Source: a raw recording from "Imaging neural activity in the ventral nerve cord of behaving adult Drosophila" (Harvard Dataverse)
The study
The authors open the dorsal thorax of adult Drosophila to image nerve cord neurons by two-photon microscopy while the tethered fly moves its legs on an air-supported ball.

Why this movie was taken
It is one whole trial of many, collected to assess the functional properties of DNa01, a pair of descending neurons projecting to leg regions of the nerve cord. Split-GAL4 line SS00731 drives GCaMP6s (cyan, calcium) and tdTomato (red, activity-independent); both together look white. Left: x-z cross-section of the neck connective, cutting axons end-on; 0.145 µm/px horizontally, vertical is depth (scale unknown, spots elongated by optics). Spots are not individually identified and may include other axons; the fly's left/right is unrecorded. Cyan rising relative to red reports calcium; shifts or changes shared by both colours suggest tissue motion, which is not corrected. Right: simultaneous infrared side view, one snapshot per frame; yellow is a computed tint marking pixels that moved during that frame. Steps and walking direction are not resolved. The panel is black where video is missing (it covers 0.7-235.5 s). 325 frames, 0.727 s apart, 0-235.5 s; each averages 2 scans, smoothed, fixed contrast. No air puff was detected. No control group.

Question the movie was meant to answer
Does calcium in these axons change during the trial, alike or differently between axons, and does any change relate to what the fly is doing?

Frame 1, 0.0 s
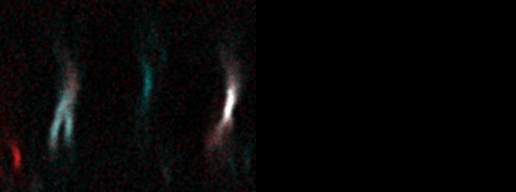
DNa01 neurons carry commands from the brain, where their cell bodies lie, through the neck connective to leg regions of the nerve cord, with one axon expected on each side. When such an axon fires, voltage-gated channels admit calcium. GCaMP6s brightens upon binding it and fades over a second or more, so each signal is a smoothed trace of recent spiking. tdTomato does not respond to calcium and serves as the reference. In other work, left-right differences in DNa01 activity accompany turning. This trial asks whether these axons change together or separately, and whether that follows the fly's movement.

At the outset, the axons, cut end-on and stretched in depth by the optics, already differ in their balance of reporters. One lateral profile is strong in both. The opposite one, which forks into two limbs, is dimmer with GCaMP slightly ahead. A faint profile between them shows almost only GCaMP, while one at the far edge shows almost only tdTomato. These differences probably reflect unequal expression as much as resting calcium, so a single frame cannot show which axon is active. The forked pair could be two neighbouring axons or one irregular profile. The behaviour video has not begun, so whether the fly is moving is unknown.

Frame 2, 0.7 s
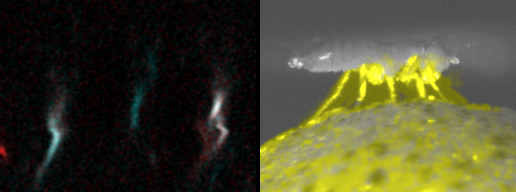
The fly is moving vigorously as the behaviour video begins: the visible legs and much of the ball surface are tinted as having moved, so the legs are probably driving the ball, as in walking. Whether this began before the video cannot be known.

In the connective, the main change is mechanical. All the axon profiles shift the same way, bend and drop in depth, and the tdTomato-rich profile is carried almost out of view. Leg and thoracic muscle contractions probably tug on the nerve cord and neck.

The forked profile is now one kinked strand, which favours the earlier idea of a single axon, perhaps doubled by movement between the averaged scans. The opposite axon dims in both reporters, so it has probably slid partly out of the optical section rather than lost calcium. GCaMP does not clearly gain on tdTomato in either lateral axon, so this interval shows movement without a distinguishable calcium response.

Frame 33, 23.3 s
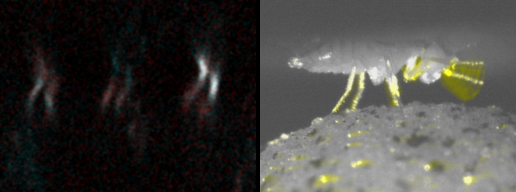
Calcium in both lateral axons falls when the fly stops and returns when it moves again, first on one side. From 7.3 to 12.4 s legs and ball are still, and GCaMP fades while tdTomato persists, leaving both axons almost purely tdTomato. The decline, with a time constant of about 1.5-2 s, is probably indicator decay after spiking subsides. The central profile keeps its GCaMP, arguing against a general loss of signal. Both axons were therefore calcium-elevated at 0.7 s, and only rest reveals the baseline.

Their timing differs. At 8.0 s the once-forked axon still holds GCaMP while the opposite one has lost much of it. Vigorous leg and ball movement resumes at 13.1 s. The once-forked axon gains GCaMP at once and has recovered by 14.5 s, whereas the opposite one stays at its floor until then, rises from 15.3 s and catches up by about 18 s. A lag of two seconds is more than indicator kinetics shared by both axons can explain, so they were probably recruited in sequence.

At 23.3 s the forelegs sweep ahead of the head, probably grooming, while the ball barely moves. The opposite axon stays GCaMP-rich; its partner is dim, and its GCaMP is slightly down. All three profiles look doubled, supporting movement between averaged scans.

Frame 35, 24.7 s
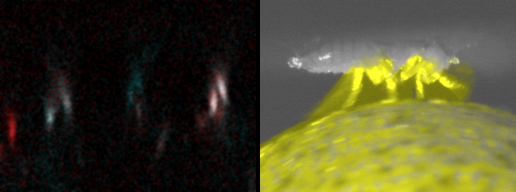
The fly switches from probable foreleg grooming to vigorous walking-like movement, and the two lateral axons change their calcium in opposite directions. By 24.0 s the forelegs have come down from in front of the head, all visible legs are sweeping and the ball is moving widely.

The once-forked axon, which leaned toward tdTomato during grooming, gains GCaMP first at its lower end, and by 24.7 s it leans toward GCaMP. The opposite axon is still GCaMP-rich at 24.0 s but tdTomato-leaning at 24.7 s. Its spiking has probably fallen while its partner's has risen, as the slow indicator lags both.

The profiles shift together and the tdTomato-rich one re-enters, so tissue is moving. A shared shift does not readily explain opposite changes in reporter balance, though sampling unevenly labelled parts of each axon could contribute. As at 16.0 s, the once-forked axon leads when movement resumes. The asymmetry might reflect turning, but walking direction is not resolved.

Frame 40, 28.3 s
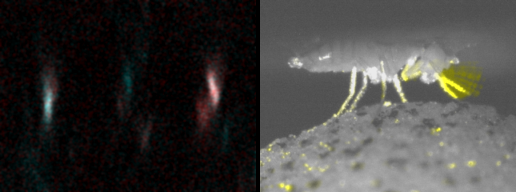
The two lateral axons keep different calcium levels as the fly goes from walking-like movement back to probable foreleg grooming. The once-forked axon becomes clearly GCaMP-rich by 25.4 s and stays so. The opposite axon remains tdTomato-leaning, whitens around 26.9 s as its GCaMP partly recovers, then leans toward tdTomato again by 28.3 s. It again follows its partner, as at 19.6 s, though tissue movement could contribute to this brief rise.

Leg and ball movement wanes from 26.9 s. By 28.3 s the supporting legs and ball are nearly still while the forelegs sweep ahead of the head. The once-forked axon's remaining GCaMP could be slow indicator decay or continued spiking.

During grooming at 23.3 s the imbalance was reversed, so grooming itself does not fix which axon has more calcium. The preceding bout, perhaps including turning, may set it. With the body quieter, the once-forked profile is a single strand, again favouring one axon.

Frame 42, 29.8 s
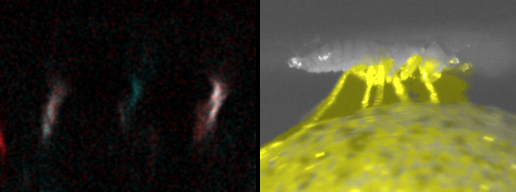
The fly leaves probable grooming for walking-like movement, and the calcium balance between the two lateral axons shifts toward the other side. By 29.1 s the hind and middle legs are moving and the ball has begun to turn; by 29.8 s the forelegs are down and the whole ball surface is moving.

The once-forked axon loses its GCaMP lead by 29.1 s and is slightly tdTomato-leaning by 29.8 s. This probably reflects indicator decay after spiking subsided, favouring that reading of its signal during grooming. The opposite axon is still tdTomato-leaning at 29.1 s, then whitens along its main strand, suggesting a modest calcium rise as movement strengthens.

The profiles bend together and the tdTomato-rich one re-enters, so tissue movement probably contributes to the once-forked axon's dimming. The central profile stays GCaMP-dominated, arguing against general GCaMP loss. My suggestion that the once-forked axon leads when movement resumes does not hold here. The recruited side may vary with the bout, perhaps with turning, which remains unresolved.

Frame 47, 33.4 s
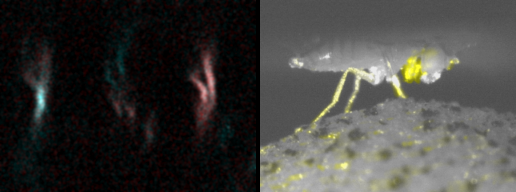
The once-forked axon regains calcium during a sustained walking-like bout and stays high as the fly stops, while its partner falls. It gains GCaMP from its lower end by 30.5 s, leans toward GCaMP through 32.7 s as legs and ball keep moving, and has a strongly GCaMP-rich core at 33.4 s. The opposite axon varies between whitish and tdTomato-leaning during the bout, then turns clearly tdTomato-leaning at 33.4 s, probably because its spiking has subsided.

By then the ball and supporting legs are nearly still and movement is concentrated in the forelegs beneath the head, perhaps the start of grooming. This repeats the imbalance seen at 28.3 s.

I gave too much weight to the once-forked axon's dimming at 29.8 s: it reversed within a frame, so tissue movement could explain much of it, and this axon may still lead as movement resumes. All three profiles are doubled at 33.4 s, so overlapping scans may exaggerate the bright core, but shared motion poorly explains the opposite changes in balance.

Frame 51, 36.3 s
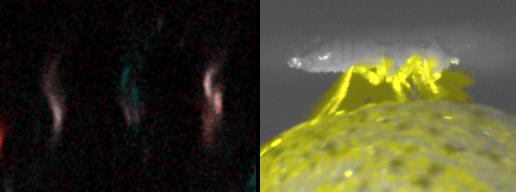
Calcium drains from both lateral axons while the fly grooms, and when walking-like movement returns it is the opposite axon that first gains GCaMP. From 34.2 to 34.9 s the forelegs sweep ahead of the head over a still ball and planted supporting legs, confirming the grooming suspected at 33.4 s. The once-forked axon's GCaMP lead shrinks and is gone by 35.6 s, while its tdTomato persists. Its partner, already tdTomato-leaning, also keeps losing GCaMP, though it is still two to three times above the balance it reached at full rest around 12 s. This shared, gradual loss fits slow indicator decay better than continued spiking during grooming.

All visible legs and the ball are moving by 35.6 s, yet neither lateral axon brightens in GCaMP. At 36.3 s the opposite axon's upper strand whitens, its GCaMP rising by about half relative to tdTomato, probably a calcium rise lagging movement, while the once-forked axon has not recovered. The tdTomato-rich profile re-enters, so tissue shift may contribute. At 13.1 s the once-forked axon was first to respond, so the order of recruitment is not fixed.

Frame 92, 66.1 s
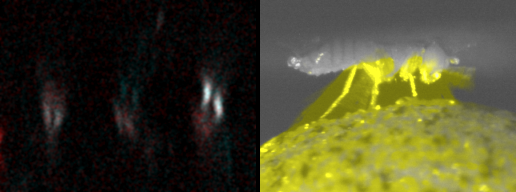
Both lateral axons raise calcium as walking-like movement continues, then exchange the lead more than once. The opposite axon goes first, regaining balanced reporters by 37.8 s, and the once-forked axon follows by 38.5-40.0 s. Both then stay elevated, suggesting a shared command, although around 44-46 s the once-forked axon dips as its partner rises to its brightest GCaMP balance so far. From 50.9 to 53.8 s this reverses: the once-forked axon becomes more GCaMP-rich than at any earlier moment, while its partner leans slightly toward tdTomato. By 56.0 s both are balanced, and at 57-58 s the once-forked axon leans toward tdTomato.

The opposite axon's main strand stays near balance from 56 s to 66.1 s, so the later change of lead comes mostly from decline in the once-forked axon, whose spiking has probably subsided. That decline begins with legs and ball moving fully, before a brief slowing at 56.7 s. Movement alone therefore does not fix which axon leads. Changing turn commands might, but direction is unresolved.

The opposite axon's lower part stays tdTomato-leaning, so it may be a separate process or unevenly labelled. Tissue movement still bends and doubles the profiles, but opposite changes in reporter balance are harder to explain that way.

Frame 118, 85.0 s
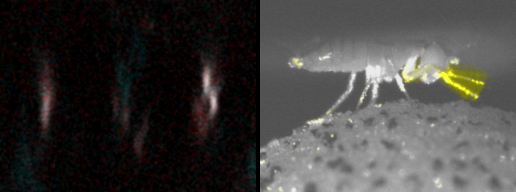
Calcium in the opposite axon drains when the fly pauses and returns only a second or two after it moves again, while its partner recovers sooner. Before the pause, walking-like movement brings the once-forked axon to a clear GCaMP lead at 72.7-75 s, with its partner still near balance, so recruitment of one does not exclude the other.

The ball slows at 77.8 s, and from 78.5 to 80.7 s it is still while the forelegs groom. The opposite axon loses about two thirds of its GCaMP signal relative to tdTomato by 81.4 s. The once-forked axon holds its GCaMP slightly longer, then declines too, though less. This fits indicator decay after spiking subsides.

Legs and ball restart at 81.4 s. The once-forked axon recovers by 82.1-82.9 s, whereas the opposite one is still strongly tdTomato-dominated at 82.1 s and rises only from 82.9 s, nearing balance by 83.6 s. Its low calcium during early movement is thus left over from the pause, with recruitment following late, as at 13.1-16.0 s. A second stop at 84.3 s brings grooming again. By 85.0 s the once-forked axon has faded toward tdTomato while its partner keeps its recent gain.

The connective also shifts sideways at the pause, bringing a tdTomato-rich profile into view at the far side, but shared displacement poorly explains the differing changes in balance.

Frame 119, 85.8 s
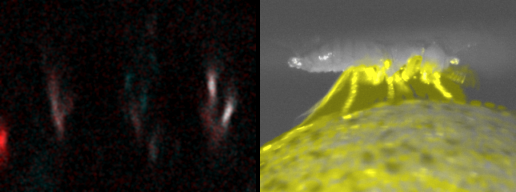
The fly breaks off grooming and begins vigorous walking-like movement within one frame, yet neither lateral axon shows a distinct new calcium rise. The forelegs have come down, leaving only a faint trace of their sweep ahead of the head, and all visible legs and the ball are now moving.

The opposite axon stays GCaMP-rich, its two strands now separated and whitish, while its lower flank remains tdTomato-leaning. The once-forked axon dims in both reporters and still leans toward tdTomato, so its dimming is probably tissue displacement rather than calcium loss. All the profiles shift the same way, bringing the tdTomato-rich one strongly into view, as leg and thoracic muscles probably pull on the connective. Side strands on both lateral axons fit movement between averaged scans.

The imbalance present during grooming therefore carries over into movement. As at 35.6 s, any calcium response may lag onset, because GCaMP6s is slow and this frame captures only the bout's start.

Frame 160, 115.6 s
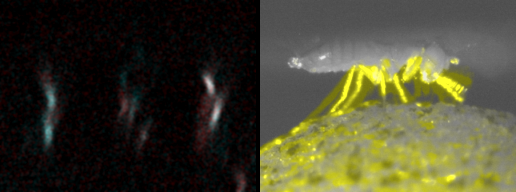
The two lateral axons trade the calcium lead during renewed walking-like movement, and the once-forked axon ends clearly ahead. Tilted toward tdTomato at 85.8 s, it is near balance by 89-92 s and leans toward GCaMP from 93.8 s, while the opposite axon is bright in both reporters.

Ball movement wanes at 95.9-96.7 s, with the forelegs apparently lifted toward the head. The opposite axon then loses about a third of its GCaMP balance and is tdTomato-leaning from 97.4 to 98.9 s, after movement has resumed, whereas its partner becomes more GCaMP-rich over the same seconds. Spiking has probably fallen on one side and risen on the other around this hesitation.

The opposite axon recovers by 100.3 s and peaks around 104-105 s as its partner dips. From 106 to 115.6 s the once-forked axon is repeatedly GCaMP-rich, most strongly at 110.5 and 115.6 s, which probably reflects sustained or repeated spiking. The opposite axon is near balance by then and dimmer in both reporters at 115.6 s, so tissue displacement could explain that dimming. At that moment movement wanes and the forelegs reach forward, perhaps before grooming. The connective shifts sideways, revealing the far tdTomato-rich profile as at 78.5 s.

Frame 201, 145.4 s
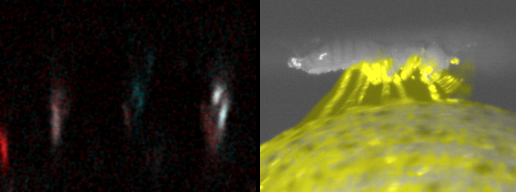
The two lateral axons exchange their calcium lead while the fly keeps up walking-like movement, so the exchange needs no pause or grooming. The possible grooming suggested at 115.6 s is not seen: legs and ball are moving widely at 120.7 s and at every later moment sampled, though brief pauses could be missed.

Both axons carry substantial GCaMP from 120.7 to 130.8 s, neither leading strongly. By 135.2 s the once-forked axon is clearly GCaMP-rich while its partner leans toward tdTomato. By 140.3 s the opposite axon has regained GCaMP, and by 145.4 s it leads strongly while the once-forked axon has faded toward tdTomato. This fits spiking that subsides on one side as it rises on the other, perhaps with changing turn commands, although direction is unresolved.

The connective moves throughout, with profiles intermittently doubled and the far tdTomato-rich one re-entering, so small differences are unreliable. The opposite changes in reporter balance are harder to attribute to shared motion.

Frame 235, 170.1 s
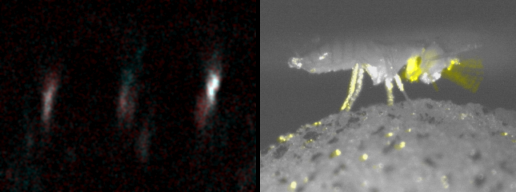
The once-forked axon rises and then falls steeply during uninterrupted walking-like movement, while its partner stays calcium-elevated into grooming. From 147.6 to 152.7 s the once-forked axon regains GCaMP, mainly at its lower end, and leans toward it with the opposite axon near balance, so the opposite axon's lead of 145.4 s lapses. By 155 s the once-forked axon is clearly tdTomato-leaning, with its GCaMP balance less than half that of a few seconds earlier, and it stays low to about 163 s before partly recovering.

The opposite axon's main strand is bright throughout, with GCaMP at or near the tdTomato level and slightly ahead while its partner is low. From about 153 to 170.1 s it therefore leads for some 17 s, far longer than a single GCaMP6s transient should last, which probably reflects sustained or repeated spiking. Legs and ball keep moving in every frame until 169.4 s, so walking-like movement alone does not keep the once-forked axon active. A sustained turning bias could explain this, but direction is unresolved.

At 170.1 s the ball and supporting legs have just become nearly still and the forelegs sweep ahead of the head. The opposite axon's remaining GCaMP is therefore probably carried over from walking rather than evidence of spiking during grooming.

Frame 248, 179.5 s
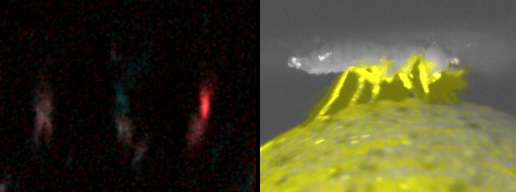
Full rest lets calcium drain from both lateral axons, and renewed movement probably recruits only one at first. Grooming ends by 171.5 s, with a foreleg settling onto the ball, and the fly then stands almost motionless through 178.1 s. The opposite axon loses GCaMP steadily from 170.1 s and is tdTomato-dominated by 174.4 s, while its tdTomato stays bright. The once-forked axon also falls to a tdTomato lean by 173.0 s. Shared decay over a few seconds in quiet tissue fits indicator unbinding after spiking subsides, and the central profile's persistent GCaMP argues against general signal loss. This repeats the resting baseline of 11.6 s, and suggests that much of the lead during grooming was residual.

The opposite axon's lower part changes little, supporting a separate or unevenly labelled process.

At 179.5 s legs and ball move vigorously. The once-forked axon shifts toward balanced reporters, perhaps an early calcium rise, though it is dimmer, displaced and crossed by a doubled image. The opposite axon stays tdTomato-dominated, so movement onset alone has not yet raised its calcium.

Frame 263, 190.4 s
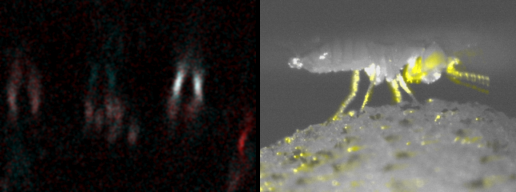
Both axons are recruited soon after the fly starts moving again, the once-forked axon first and weakly, the opposite axon second and strongly. The early rise seen in the once-forked axon at 179.5 s develops: by 180.3 s its GCaMP balance is about three times its resting level, though its reporters are still only near balance, and it then sinks back to a tdTomato lean by 183.2 s. The opposite axon is still tdTomato-dominated at 180.3 s, then gains GCaMP rapidly, and its main strand is balanced by 181.7 s. tdTomato remains, so this reporter-specific gain indicates calcium entry, probably from a burst of spiking. A delay of one to two seconds between axons sharing an indicator suggests separate commands. The lower part stays tdTomato-leaning, again suggesting a separate or unevenly labelled process.

The opposite axon stays elevated through a brief halt with the forelegs reaching forward at 182.5-183.2 s and renewed walking-like movement from 183.9 to 189.7 s. Its partner joins again at 186.8-188.3 s, reaching balanced reporters, then fades, so the two overlap for a few seconds. At 190.4 s the forelegs again reach ahead over a ball that has just become nearly still, so the opposite axon's GCaMP could be indicator decay or continued spiking. The profiles are doubled by movement between scans, which cannot by itself explain this lead.

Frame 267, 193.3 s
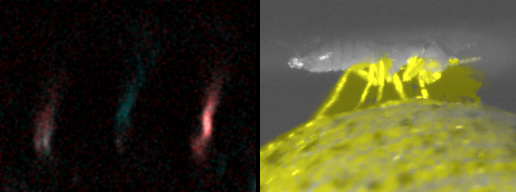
The opposite axon loses its calcium lead while the fly grooms, so the GCaMP left at 190.4 s was mostly decay of the earlier response rather than continued spiking. Over a still ball and planted supporting legs, the forelegs sweep ahead of the head through 191.9 s. Meanwhile the axon's main strand goes from GCaMP-rich to whitish at 191.2 s and increasingly tdTomato-leaning by 192.6 s. Its tdTomato stays bright and the central profile keeps its GCaMP, which argues against general signal loss. The decline over two to three seconds fits slow calcium unbinding, as at 34.2-35.6 s.

A foreleg comes down at 192.6 s, and by 193.3 s all visible legs and the ball move vigorously. The opposite axon is then strongly tdTomato-dominated and still declining, so movement onset has not yet recruited it. The once-forked axon, tdTomato-leaning and near its resting balance during grooming, gains GCaMP at its lower end, roughly doubling its balance within a frame, probably an early calcium rise. The profiles also drop and tilt together, so tissue movement may add to this, but the same order, once-forked axon first, appeared at 13.1, 81.4 and 179.5 s.

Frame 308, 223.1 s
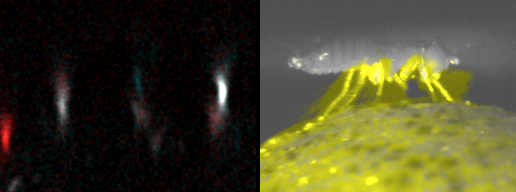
Renewed walking-like movement recruits the once-forked axon first and the opposite axon about a second later, after which the opposite axon stays elevated while its partner rises and falls. The once-forked axon becomes clearly GCaMP-rich by 194.1-194.8 s, when the opposite one is still tdTomato-dominated. By 196.2 s the opposite axon's reporters are balanced, and its partner then fades to a tdTomato lean by 198 s. Spiking probably began on one side and passed to the other, perhaps with a change in turn command.

From 199 to 218.8 s the opposite axon's main strand is mostly balanced to GCaMP-leaning, probably reflecting sustained or repeated spiking. The once-forked axon becomes strongly GCaMP-rich twice, at 205-207 s and 212-214 s, with its partner also bright, then falls to a tdTomato lean by 217 s. The axons therefore overlap at times rather than strictly alternate.

Movement is interrupted briefly at 197.0 s, when the ball slows and the forelegs sweep forward, and at 218.8 s, when legs and ball stop for about one frame. The opposite axon dips modestly after the second stop, to just below balance at 219.6-220.3 s, and recovers by 221.7 s. At 223.1 s both reporters are bright enough to blend to white, so no further calcium rise can be claimed. Doubled strands and a shifting central profile reflect continued tissue displacement.

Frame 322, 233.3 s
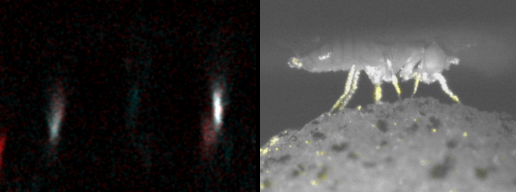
The two lateral axons diverge in calcium during the last stretch of walking-like movement, then converge just before the fly stops. The opposite axon is strongly GCaMP-rich at 228.2 and 229.7 s, while the once-forked axon fades to a clear tdTomato lean. By 231.9 s, with legs and ball still moving widely, the once-forked axon has regained GCaMP toward its lower end, and its partner has shifted to a more balanced, slightly tdTomato-leaning mix. One side's spiking has probably risen as the other's subsided, before any halt, perhaps with a change in turn command, though direction is unresolved. Doubled profiles show continued tissue movement, which poorly explains these opposite shifts.

At 233.3 s the fly stands with its legs planted on a nearly still ball and no foreleg sweep. Both axons still hold GCaMP, more than at the resting baselines of 11.6 and 174.4 s. Because the stop is at most about 1.5 s old, this is probably slow indicator decay rather than spiking at rest.

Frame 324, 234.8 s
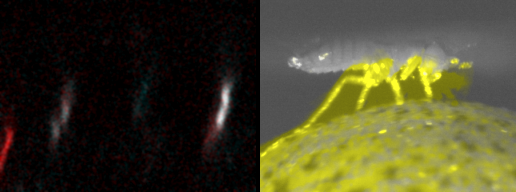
Both lateral axons lose part of their GCaMP lead as the fly starts moving again, so the calcium left at 233.3 s was probably residual. The fly's posture is unchanged at 234.0 s, but its legs have begun to move; by 234.8 s all visible legs and the ball are moving vigorously.

The once-forked axon, GCaMP-rich at its lower end during the pause, leans slightly toward tdTomato at 234.0 s and is roughly balanced at 234.8 s. The opposite axon's main strand goes from GCaMP-leaning to nearly balanced, still above its resting baseline, while its lower part stays tdTomato-leaning. Indicator decay fits best, although the profiles tilt together and the tdTomato-rich one re-enters, so tissue movement contributes.

Neither axon shows a distinct rise at onset, as at 35.6 and 85.8 s. Across the trial, calcium is lowest at prolonged rest and higher during many walking-like bouts, but the leading side varies. Turning could explain that, but direction is unresolved.

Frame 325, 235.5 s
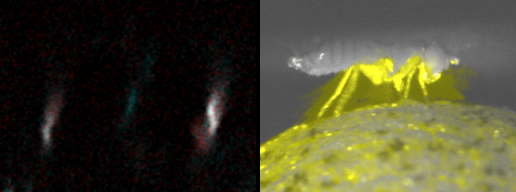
The fly keeps up vigorous walking-like movement, with all visible legs and the ball still moving, but neither lateral axon shows a clear new calcium rise by the end of the trial.

The once-forked axon becomes a single strand, and its lower end brightens in both reporters to a roughly balanced mix, so better focus or less blur between scans explains this more readily than calcium entry. The opposite axon's main strand stays nearly balanced. Only a small spot leans toward GCaMP, too local to count as recruitment, and the lower flank remains tdTomato-leaning. All profiles shift sideways together, carrying the tdTomato-rich one out of view, as leg and thoracic muscles probably pull on the connective.

Both axons therefore remain above their resting baseline, probably on residual calcium. Because earlier responses sometimes lagged movement onset by a second or more, the recording ends too soon to show whether this bout recruits either axon.

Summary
DNa01 neurons carry brain commands through the neck connective to leg regions of the nerve cord. Spiking admits calcium, which GCaMP6s reports slowly against tdTomato. Two lateral profiles, the once-forked axon and the opposite axon, are probably the DNa01 pair.

Both drained to a tdTomato-leaning baseline whenever the fly stood still for several seconds (7.3-12.4 s and 170.1-178.1 s), with time constants of about 1.5-2 s, and refilled after walking-like movement resumed. During movement the lead changed repeatedly. The once-forked axon led around 25-28, 33, 51-54, 72-75, 110-116, 134-136 and 194-195 s; the opposite axon around 57-58, 143-147, 153-170, 182-186 and 227-231 s. Both were elevated together at times (38-43, 205-209 s). Several exchanges needed no halt, as at 135-145 and 152-155 s.

Calcium also faded during grooming when the ball was still (34.2-35.6, 78.5-81.4, 190.4-192.6 s). Leg and body movement repeatedly displaced the connective, so small or shared changes are unreliable. The trial ended with both axons moderately elevated.

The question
This movie answers partly. Calcium clearly changes, alike when the fly stops and often oppositely while it walks. The best evidence is shared decay in quiet tissue at 170.1-178.1 s and the reversal at 135-145 s during unbroken movement. In sustained walking-like movement the two GCaMP/tdTomato ratios are negatively correlated (about -0.5, and -0.7 in another trial of the same fly), whereas the axons' tdTomato signals vary together during movement, so shared tissue motion poorly explains it.

Calcium is lowest during prolonged stillness and higher during most movement. Movement alone does not set each axon's level: the once-forked axon stayed low at 155-163 s and near 230 s while legs and ball moved. Grooming shows no separate signature: with the ball still, earlier calcium decays. Whether turning sets the side is unresolved here, as are axon identity and causation, in one uncontrolled trial.

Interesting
1. The axons partly behave as a see-saw in sustained movement, and one can lead for many seconds (opposite axon, about 153-170 s). In electrophysiological work DNa01 predicts sustained, low-gain steering and falls silent-ward (hyperpolarizes) when the fly briefly stops, and steering commands often rise on one side as they fall on the other (PMC12279373). The opposite changes are fairly certain; that they mean steering here is a guess. Ball rotation tracking alongside motion-corrected ratios, then one-sided silencing, would test it.

2. The axons were often recruited in sequence. In four of five restarts after at least three still frames (13.1, 81.4, 179.5, 193.3 s) the once-forked axon rose first and the opposite one followed one to two seconds later; at 35.6 s the order reversed. In another trial of this fly the opposite axon was usually first, so this is not a fixed property of either axon. It might reflect the direction of the first turn. The order is moderately certain, its cause unknown. Because the indicator is slow, the movie cannot show whether spiking precedes movement; electrophysiology at walking onset, with turning recorded, would resolve it.

3. The opposite axon's lower part stayed tdTomato-leaning while its main strand brightened (66.1, 181.7 s), and its balance changed only modestly between rest and walking. It could be another neuron's process, or part of the same axon with uneven labelling or blur from the main strand. The difference is moderately certain, its cause unknown. Single-cell labelling and tracing the profile through serial optical sections would distinguish these.

